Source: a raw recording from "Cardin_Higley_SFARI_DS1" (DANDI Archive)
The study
MeCP2 regulates gene expression; its loss causes Rett syndrome and its excess causes MECP2 duplication syndrome. The authors imaged large-scale neocortical activity in awake, head-fixed control, MeCP2 knock-down and MeCP2 overexpression mice.

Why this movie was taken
It is one recording of many, collected to compare the groups; this excerpt was not chosen for what it shows. It is from male mouse 112, CRISPR MeCP2 knock-down. The dorsal neocortex, both hemispheres, is seen from above, possibly rotated or mirrored. GCaMP brightens with neural activity; each pixel pools many cells. The authors corrected for blood-flow effects, but changes along the midline and rear veins are likely residual blood signal, and mottling is noise. Left: fluorescence, fixed contrast, gamma 0.7. Right: dF/F against each pixel's mean in this clip, smoothed, black -2.4% to white +3.5%, dim and noisy pixels damped. 200 frames, 0 to 59.7 s, 0.3 s apart, each averaging 3 raw frames; lines were subsampled and interpolated. No motion or bleaching correction was added. Spatial scale not recorded. No stimulus is listed. Wheel speed (2 s means) is 0 except 1 cm/s at 36-38 s. Face movement (0-100 session scale) is 32-34 at 20-30 s, about 30 at 32-34 and 36-38 s, 25-28 at 48-52 s, otherwise 6-25.

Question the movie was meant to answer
Does pooled cortical calcium signal change over this minute, where and when, and does any change accompany face or wheel movement?

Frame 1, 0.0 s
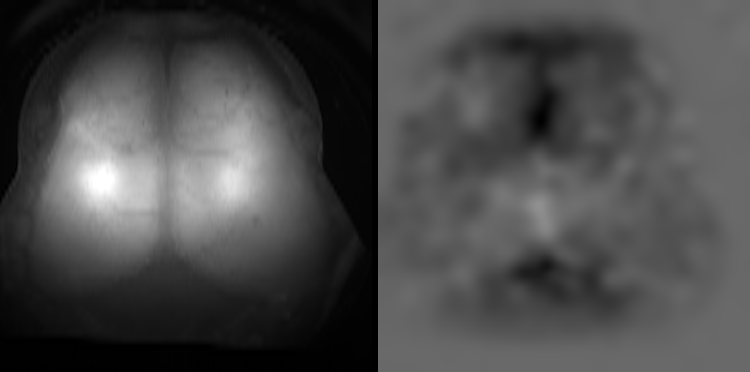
The dorsal neocortex of this awake mouse is in a quiet state, with pooled calcium near or slightly below its average for the minute. Its sheet of excitatory and inhibitory neurons spans both hemispheres, with frontal and motor areas probably at the narrow end, and somatosensory, retrosplenial and visual areas further back. Thalamic input, callosal links and neuromodulators such as acetylcholine and noradrenaline coordinate these areas; in other mice, arousal and facial movement often bring broad, bilateral rises in activity. Spiking and synaptic input let calcium into neurons, where GCaMP binds it and brightens, so each pixel reports many cell bodies and processes, more slowly than the spikes themselves.

MeCP2 binds methylated DNA and tunes neuronal gene expression, so its knock-down could alter this coordination, though one animal cannot show that. The recording asks whether spontaneous activity follows movement of the face.

At this moment the wheel is still and face movement is low. Frontal and lateral cortex sit slightly below their means, while posteromedial cortex is close to its own. The strongest deviations follow the midline and rear veins, so they are probably residual blood signal. The two very bright patches in raw fluorescence may reflect indicator level or illumination and do not by themselves indicate active neurons.

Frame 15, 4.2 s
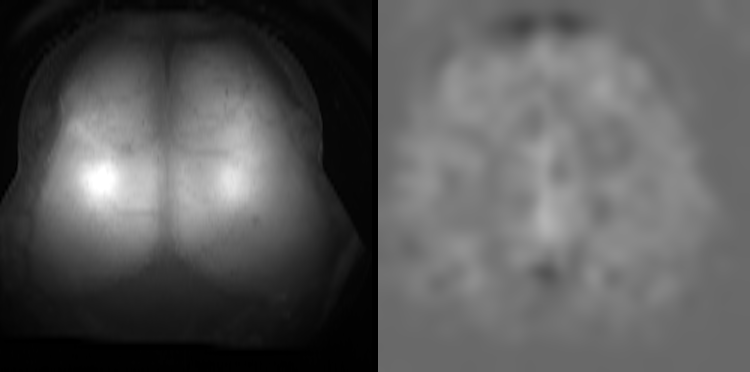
The cortex shows brief, bilateral activity within an otherwise quiet state. At 1.5 s, paired frontal patches and a lateral pair, stronger in one hemisphere, rise above their surroundings; the frontal pair lasts to 1.8 s and has faded by 2.1 s. Their symmetry favours a short burst of neuronal activity over mottling. Frontal motor areas and lateral, possibly face-related, sensorimotor areas were probably recruited together through callosal and long-range corticocortical or thalamic connections. The wheel is still and face movement low, so no sustained movement accompanies it, although 2 s averages could hide a twitch.

The pattern then reverses. At 3.0-3.3 s both frontal areas sit about 1% below their means while posteromedial cortex is mildly raised. The bright midline and rear venous signal peaks at 2.7-3.0 s, so residual blood signal probably contributes, but the rise spreads beyond the vessel, so retrosplenial firing could add to it.

By 4.2 s, most of both hemispheres has shifted to about 0.6% above its mean, within 0.6 s of being slightly below it. Such a weak, diffuse rise could reflect shared thalamic or neuromodulatory drive, but residual blood signal or illumination change could also contribute.

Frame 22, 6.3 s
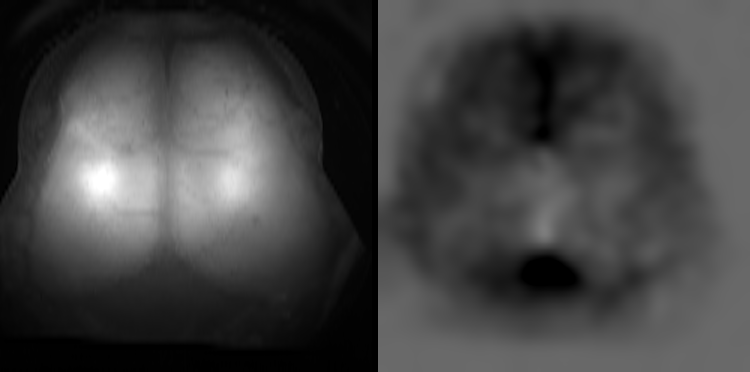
The cortex loses the weak, diffuse rise seen at 4.2 s almost at once: by 4.8 s most of both hemispheres is slightly below its mean, and it hovers near there until 5.7 s. So brief a rise argues against a sustained, neuromodulator-driven change of state.

A deeper, bilateral fall follows. It starts at 6.0 s in frontal cortex and the lateral cortex of one hemisphere, and by 6.3 s reaches about 1.1% across both hemispheres and 1.6% in frontal areas, while posteromedial cortex stays closer to its mean. Neurons in frontal and lateral areas may have briefly fired less together, perhaps as shared thalamic or corticocortical excitation lapsed, letting calcium be pumped out and GCaMP dim.

However, the anterior midline and rear venous confluence darken most, and at the same time, so imperfectly corrected blood absorption probably contributes. This pattern therefore cannot establish neuronal silencing. The wheel is still and face movement low, so no sustained movement accompanies the fall.

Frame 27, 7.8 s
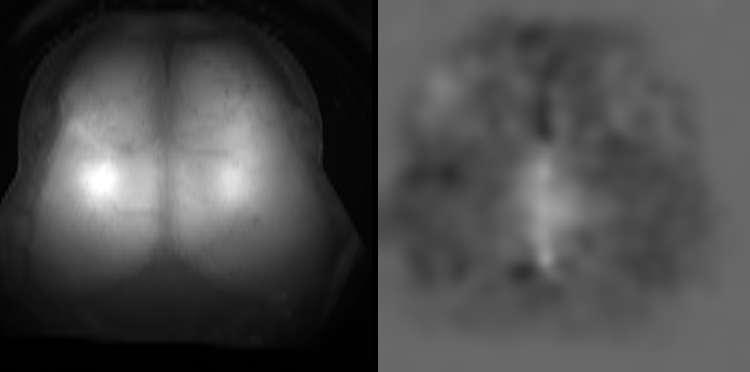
The cortex is coming out of its dip: frontal and lateral areas are lowest at about 6.6 s and recover over roughly 1.2 s. Frontal cortex is still about 1% below its mean at 7.5 s, and sits about 0.6% below it at 7.8 s. If the dip was neuronal, shared excitation probably lapsed for about a second and then returned, with new calcium entry offsetting extrusion. The anterior midline also darkens most at 6.3-6.9 s and lightens alongside frontal cortex, so residual blood signal remains a strong alternative there. The rear venous confluence follows a different course, staying dark until 7.5 s and clearing only at 7.8 s, so one vascular change does not explain everything.

Posteromedial cortex barely shares the dip. It stays near its mean, and by 7.8 s a rise along the midline extends slightly into the adjacent, probably retrosplenial, cortex. Retrosplenial neurons may be firing more, but the midline peak points to residual blood signal. The wheel is still and face movement low, so no sustained movement explains the recovery.

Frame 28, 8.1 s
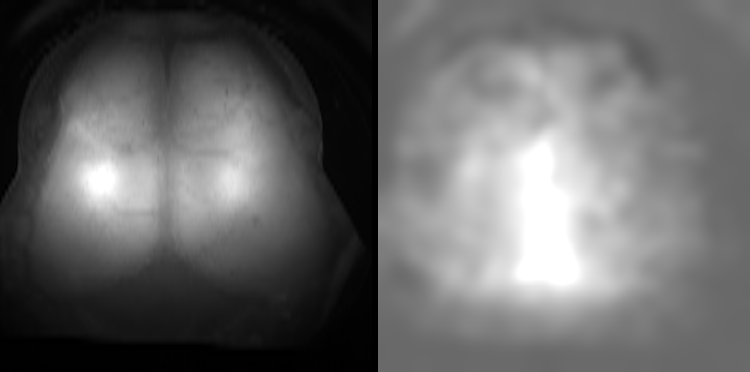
Posteromedial cortex on both sides of the midline brightens abruptly, in a strip that is probably retrosplenial, and the rest of both hemispheres shifts more weakly from below to above its mean. This is the fastest change so far, and the strip exceeds the +3.5% display limit within 0.3 s, so its true peak is hidden. A synchronous retrosplenial burst, with calcium entering many neurons and their processes, could rise this fast; blood-volume responses usually build over about a second. Shared thalamic, hippocampal or callosal input could recruit both sides together. In quiet, head-fixed mice hippocampal ripples spread into granular retrosplenial cortex (PMC7181800), but around awake ripples superficial retrosplenial voltage mostly falls even though glutamate input rises (PMC9876570). A ripple link is therefore only a guess, and hippocampus is not recorded here.

The strip is wider than the midline vessel, so the faint rise at 7.8 s, which I leaned toward calling blood signal, may have been this event's onset. Still, it follows the midline to the rear veins, and faint brightening beyond cortex points to scattered cortical light or a shared optical error. With the wheel still and face movement low, no sustained movement explains it.

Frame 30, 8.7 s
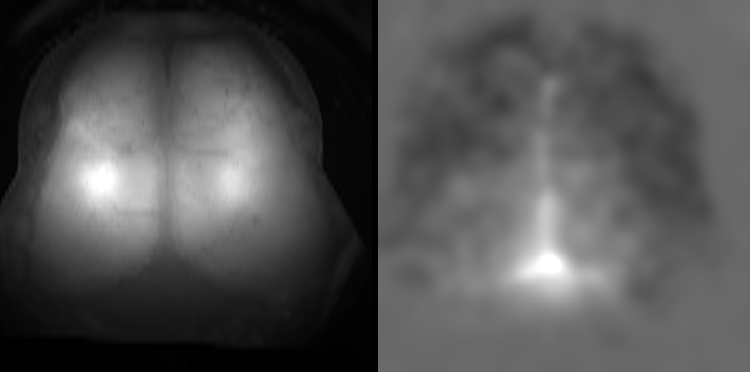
The burst in posteromedial, probably retrosplenial, cortex is ending, and activity falls back in a regional order. At 8.4 s lateral and frontolateral areas have already dropped to near their means and medial frontal cortex to about 0.6% above, while the posteromedial strip is still near the display limit and its neighbours, probably including visual areas, stay raised in both hemispheres. By 8.7 s posterior areas have fallen to within 1% of their means, and frontolateral cortex is clearly below its own. Neurons probably stopped firing together as shared input lapsed, so calcium extrusion outpaced entry and GCaMP dimmed, with the strongly recruited posterior areas lagging. This staggered decline argues against a uniform illumination change as the whole cause.

The strip also narrows toward the midline, leaving a thin line and a bright rear venous confluence. That remnant follows the vessels, so it is probably residual blood signal, which suggests the 8.1 s event mixed a neuronal rise with a vascular one that outlasts it by a fraction of a second. The wheel is still and face movement low, so neither explains the decline.

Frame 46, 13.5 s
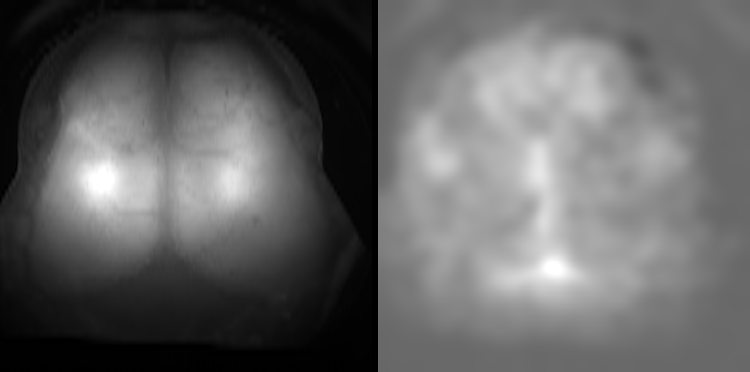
The cortex first sinks further, then is recruited again in a different pattern. By 9.0 s both hemispheres have dropped about 1.1% below their means, most at a lateral site in one hemisphere, and frontal and lateral areas stay low through 10.2 s before returning close to baseline at 10.5-11.1 s. A lapse in shared excitation after the burst could do this. The rear venous confluence does not simply fade: it falls almost to its mean by 9.0 s, brightens again to about +2% at 9.6 s, then declines. The vascular signal therefore ran a course of its own and was not just a slow remnant of the burst.

At 12.0 s weak paired frontolateral bands appear. Between 12.6 and 13.5 s the rise spreads to both hemispheres, about 1.3% above their means at 13.5 s, and most strongly in paired frontal patches and a lateral pair brighter on one side. This resembles the 1.5 s event, although the stronger lateral side has switched hemispheres, so callosal and thalamocortical loops may be repeatedly recruiting the same motor and sensorimotor areas. A broad arousal signal could add the diffuse part, but the bright midline, rear veins and spread behind cortex suggest blood or optical error contributes. The wheel is still and face movement low, so no sustained movement accompanies it.

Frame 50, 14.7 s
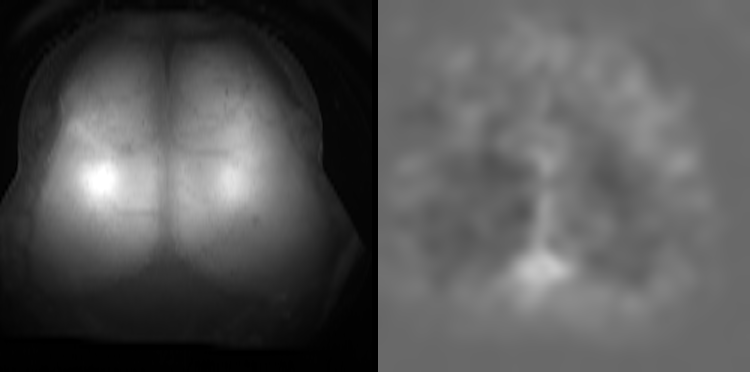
The cortex ends its second frontal and lateral recruitment within about a second, probably as shared corticocortical or thalamic excitation lapses and neurons extrude calcium faster than it enters. The paired frontal patches and lateral pair lose their distinctness first: by 13.8 s they blend into a diffuse rise across both hemispheres. That rise weakens at 14.1 s, and by 14.4-14.7 s central and posterior cortex lies slightly below its mean on both sides, while frontal cortex and parts of the lateral rim stay near or slightly above theirs. This reverses the 8.4 s order, when posterior areas outlasted frontal ones, so the areas recruited most strongly each time may simply take longest to settle. Such a difference also argues against illumination change alone.

The rear venous confluence instead dims, flares at 14.1 s while cortex is falling, then dims again, supporting a vascular source. The wheel is still and face movement low, so no sustained movement accompanies this decline.

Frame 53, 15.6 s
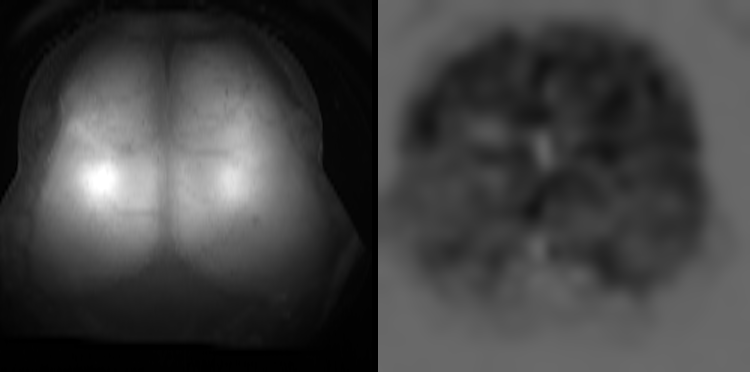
The cortex drops into its broadest dip so far, as neurons across both hemispheres probably lose shared excitation and fire less together. Activity is close to its mean almost everywhere at 15.0 s, slips below it at 15.3 s with frontal areas leading, then falls steeply by 15.6 s to about 1.3% below, deepest in frontal and lateral cortex and milder posteriorly. A brief lapse in thalamocortical and recurrent drive, as in cortical down states during quiet wakefulness in other mice, could do this, but pooled calcium cannot show silence.

Frontal and lateral areas outlasted the others at 14.7 s yet now fall furthest, so slow settling after strong recruitment no longer explains their behaviour well.

Unlike at 6.3 s, the rear veins do not darken most, which weakens a venous explanation. However, a midline spot flips from dark to bright within 0.3 s, so local blood signal or an error shared across the field could contribute. The wheel is still and face movement low.

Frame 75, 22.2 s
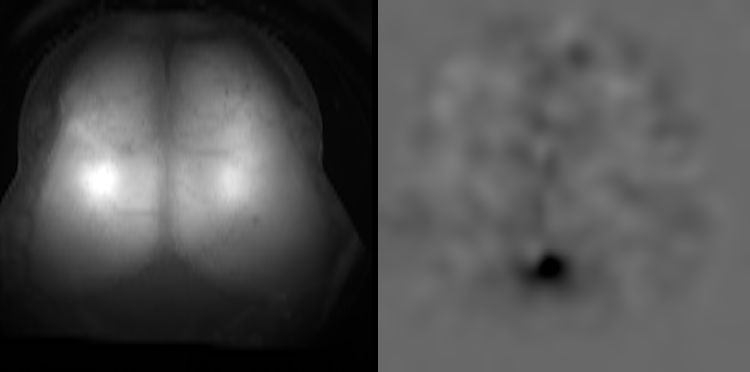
The cortex recovers from its dip only at the back, then sinks into a long, broad low that lasts until about 21.5 s. By 16.2-16.8 s posterior areas on both sides have returned to or slightly above their means while frontal cortex stays 1-2% low, so excitation probably returned to visual and neighbouring areas first. Frontal and then posteromedial cortex are still low at 17.7 s. From 18.6 s both hemispheres fall together, to about 1.5% below their means at 19.8 s, recover by half at 20.4 s, and fall again to 1.5% at 21.3 s, the deepest levels so far. By 21.9-22.2 s most cortex is back near its mean. Shared thalamocortical drive may have waned for several seconds.

The deepest darkening follows the anterior midline from 16.2 to 21.3 s, and the rear confluence joins from about 18 s, both reaching the display limit. Added blood that absorbs light probably causes much of this, so medial frontal dimming cannot be read as neuronal silencing.

Face movement rises to 32 in the 20-22 s average, with the wheel still, yet the 21.3 s low falls inside it. The cortex therefore shows no immediate broad activation; its recovery by 22.2 s could reflect arousal.

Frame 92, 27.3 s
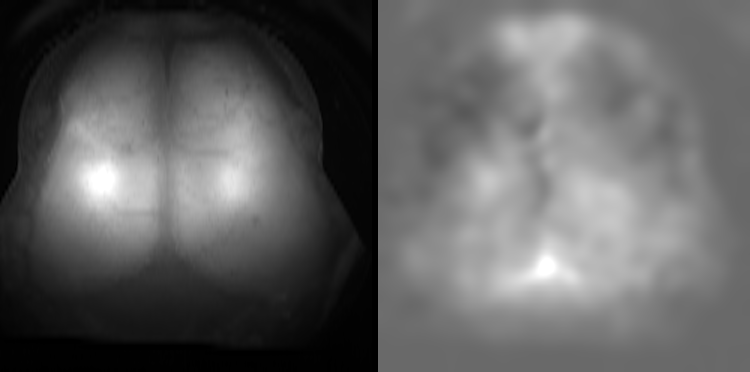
The cortex recruits frontal areas briefly, then a broad posterior territory, during the minute's most sustained face movement so far. Most of both hemispheres slips mildly below its mean at 24.0-24.6 s while face movement stays at 32-34, which weakens my suggestion that the 22.2 s recovery reflected arousal. At 25.5 s a bilateral frontal arc rises while posterior cortex is low, and it has largely faded 0.3 s later. Posteromedial cortex then rises weakly at 26.1-26.4 s, alongside the anterior tip.

At 27.0 s paired central and posterior patches appear, stronger in one hemisphere, and by 27.3 s medial and posterior cortex, probably including parietal and visual areas, is 1-2% above its mean on both sides, while paired frontolateral regions stay near theirs. Shared thalamic or callosal excitation could do this; the frontal arc ended over a second earlier, so a frontal-to-posterior relay is less likely. The regional contrast argues against uniform illumination change, and a midline darker than its flanks argues against midline blood as the source. The rear confluence, however, goes from dark through neutral to bright with arms along the veins, so vascular signal probably contributes there and perhaps at the frontal tip.

The wheel is still, and steady averaged face movement does not explain the timing.

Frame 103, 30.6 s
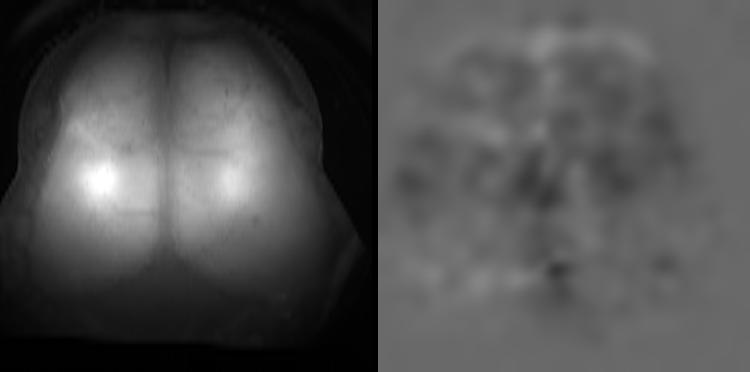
The posterior cortex is recruited in two bouts that together hold the cortex above its mean for almost three seconds, then sinks back, so shared thalamic or long-range corticocortical excitation probably weakens, returns and lapses. The first bout fades by 27.9-28.2 s to slightly above its mean. The second lifts both hemispheres by about 1% at 28.5-28.8 s, stronger in one hemisphere, while parts of frontolateral cortex stay lower. From 29.4 to 29.7 s frontolateral cortex joins and the rise becomes almost even, and by 30.6 s most cortex is patchily at or below its mean.

The rear venous confluence behaves differently: it is brightest at 27.6-27.9 s as the cortex is falling, dark at 28.5 s, bright again at 28.8-29.1 s and darkest at 30.0 s. Slow vessel dilation alone would not reverse this fast, so pulsation or correction error probably adds to it.

The frontal rim stays raised through both bouts and fades by 30.6 s, as face movement drops after 30 s. Motor or arousal-related activity could sustain it, and this raised stretch coincides with the end of the high face movement, though that began seven seconds earlier. At 27.9 s the rim joins the bright anterior midline, so blood signal probably contributes. The wheel is still.

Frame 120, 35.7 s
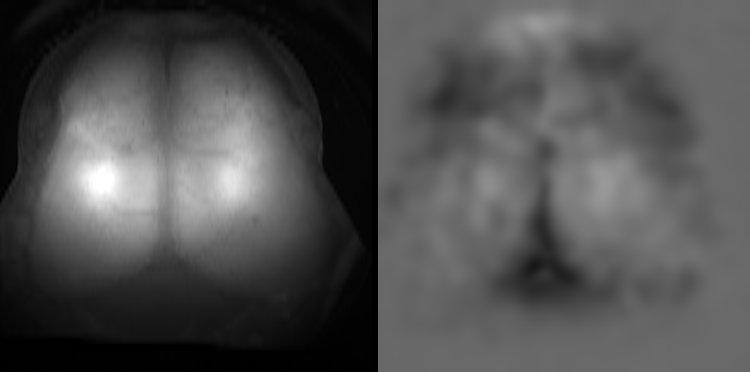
The cortex rises briefly, passes through another broad dip, rebounds, dips again, then settles into a regional pattern. A diffuse rise of about 0.5% at 31.2 s is gone by 31.5 s. Both hemispheres then fall between 31.8 and 32.4 s, almost evenly, to about 1.1% below their means, stay low through 33.0 s, and by 33.9 s are mildly above, most in medial frontal cortex. A lapse and return of shared thalamocortical drive fits this. But the posterior midline and rear confluence darken most, so blood volume probably contributes. Face movement averages about 30 at 32-34 s, covering both dip and rebound, so the cortex shows no simple movement-linked rise.

A patchy state at 34.8 s deepens by 35.4 s, when frontolateral cortex is lowest on both sides. By 35.7 s central and posterior cortex has risen to or above its mean, while frontolateral areas have recovered only partly and remain lowest. Shared input therefore probably returned to central and posterior areas first. This repeats the 27.3 s arrangement, now with dark rear veins, which makes the rear venous signal a less likely source of both. The raised patches lie near the brightest fluorescence, so stronger indicator signal may shape their position. The wheel moves slightly in the next 2 s average, so preparation for movement is possible but unproven.

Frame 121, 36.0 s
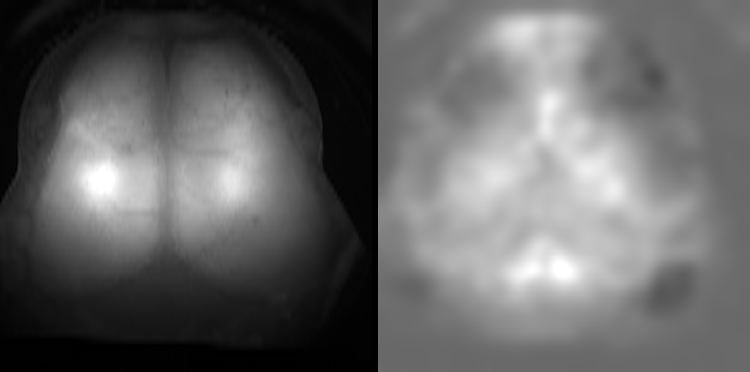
The central and posterior cortex is recruited much more strongly within 0.3 s. Paired oblique bands, from near the midline outward and backward through probably somatosensory and parietal cortex, rise to about 2% above their means on both sides. This builds on the weak rise at 35.7 s, while frontolateral areas become less dark but stay lowest. Calcium entering many neurons as they fire together could rise this fast, and the bilateral regional pattern suggests shared thalamic or callosal drive rather than illumination change alone.

The burst falls at the start of the only 2 s average with wheel movement, and face movement is about 30. Limb feedback, motor preparation or arousal could contribute, but the averages cannot show which came first.

The rear confluence flips from dark to beyond the display limit, too fast for ordinary vessel dilation. Fast blood signal, correction error or light scattered from active cortex is therefore likely there, and probably adds to the bright anterior midline and frontal tip. The brain shows no measurable sideways shift, so lateral movement is an unlikely source. Faint brightening behind cortex suggests the bands may be partly inflated too.

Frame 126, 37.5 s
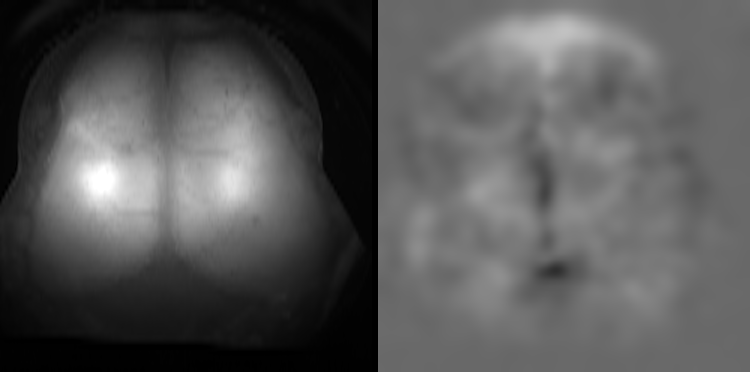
The central cortex reaches its strongest, broadest recruitment so far, then loses most of it within about a second. By 36.3 s the oblique bands have condensed into paired patches, probably in limb somatosensory or neighbouring parietal cortex, which pass the display limit. The lead switches hemispheres by 36.6 s, as most other cortex, including frontolateral areas, also rises and both hemispheres average about 2.3% above their means. Alternating limb feedback or staggered callosal and thalamic drive could cause the switch; fixed indicator brightness or shared illumination alone could not.

By 36.9 s the patches have roughly halved but still stand well above their means, and by 37.5 s most cortex is near its mean, as calcium extrusion probably overtakes entry. This is the clearest match with movement, in the only 2 s average with wheel motion and with face movement about 30, but its order and cause remain unknown.

The rear confluence stays bright until 37.2 s, then darkens with the midline, so residual blood signal or correction error probably contributes. The frontal rim outlasts the burst, perhaps through motor activity or a similar error.

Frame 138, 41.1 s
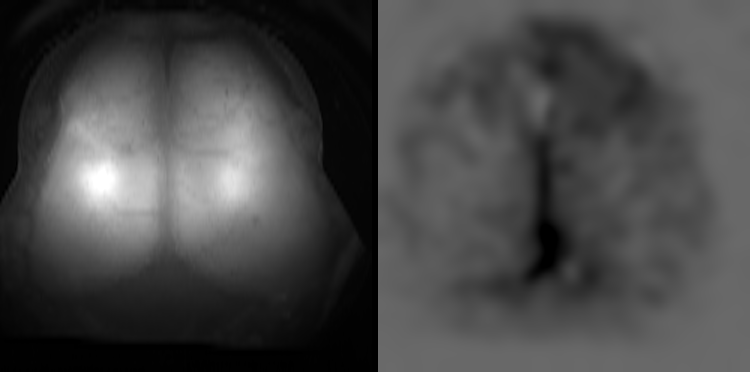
The cortex does not hold the activation seen around the wheel movement. It hovers mildly above its mean until 38.7 s, then falls twice as face movement drops and the wheel stops. The first fall comes within 0.3 s, at 39.0 s, and is shallow over most cortex; by 39.3 s posteromedial cortex, probably retrosplenial and neighbouring parietal areas, leads it at about 1% below its mean. A medial patch, mainly in one hemisphere, is still low at 39.9 s, and most cortex is near its mean by 40.5 s. Waning arousal or thalamic drive could cause this dip, but so could delayed vessel dilation after the 36.3 s burst.

The second fall is broader: by 41.1 s both hemispheres are below their means, with frontal cortex lower on one side. The posterior midline and rear confluence darken far more, in a narrow vessel-shaped band, so blood signal probably dominates there, and neuronal silencing cannot be inferred.

At 38.7 s the frontal rim extends along one lateral edge, where dim tissue meets the skull border. An optical or correction error at that edge therefore competes with the motor activity I suggested.

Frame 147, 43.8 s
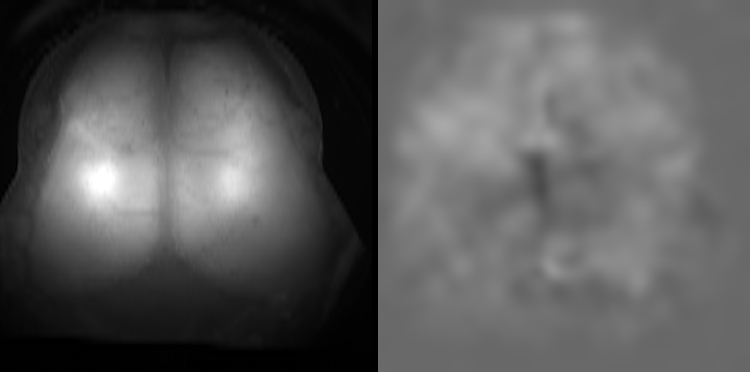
The cortex recovers from its dip, then recruits frontal and lateral areas without sustained movement. Both hemispheres are still low at 41.4 s, but by 42.0 s central and posterior cortex is near or slightly above its mean while frontolateral areas lag, so shared excitation probably returned to the posterior areas first, as at 16.8 s. Cortex then stays patchy and near its mean until 43.2 s, with one frontolateral site still low.

By 43.8 s both hemispheres have risen, most in frontal cortex and in lateral, probably sensorimotor, areas that are stronger on one side; medial central cortex is raised least. This reverses the 36 s arrangement and resembles 1.5 and 13.5 s, which supports a recurring frontal-lateral network driven by callosal or thalamic loops.

The rear confluence nearly clears by 42.0 s, darkens strongly again at 43.2 s and is bright-rimmed by 43.8 s, too fast for vessel dilation alone, so movement or correction error may add to the rise. The wheel is still and face movement low.

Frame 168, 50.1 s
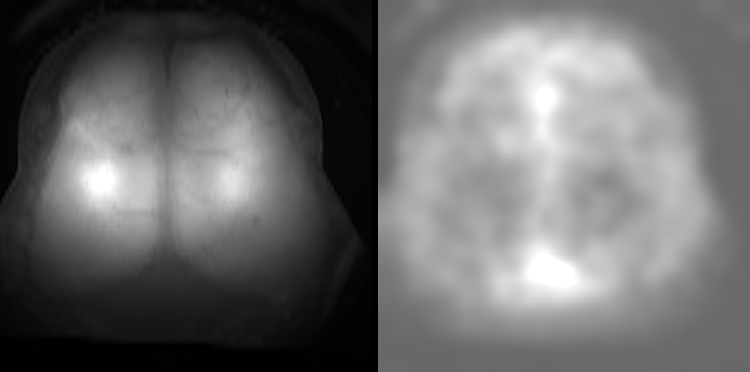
The cortex strengthens its frontal and lateral recruitment, keeps a weak form of it for several seconds, then enters a much broader rise in two steps. Frontal cortex peaks at about 1.5% above its mean at 44.1 and 44.7 s, in a bilateral frontal-lateral arc around a less raised central region. By 45.9 s mainly frontal cortex remains up, and by 46.8 s central and posterior areas are below their means while frontolateral cortex hovers at or mildly above its own through 48.3 s. Shared thalamocortical excitation probably waned first posteriorly.

At 48.9 s central and posterior cortex jumps to about 1.5% above its mean within 0.3 s, and partly falls back by 49.2 s. By 50.1 s nearly all cortex is well above its mean, strongest in frontal areas. Face movement is 25-28 from 48 s with the wheel still, so arousal or facial motor activity could contribute; a similar raised stretch came at 27-30 s with face movement at 34, but equally strong face movement at 20-27 s brought none.

The rear confluence and anterior midline saturate and brightness spills behind cortex, implicating blood or optical error. The least raised paired patches overlie the brightest fluorescence, but the pattern as a whole does not grow with dimness as added light would predict, so a recurring frontal-lateral network remains plausible.

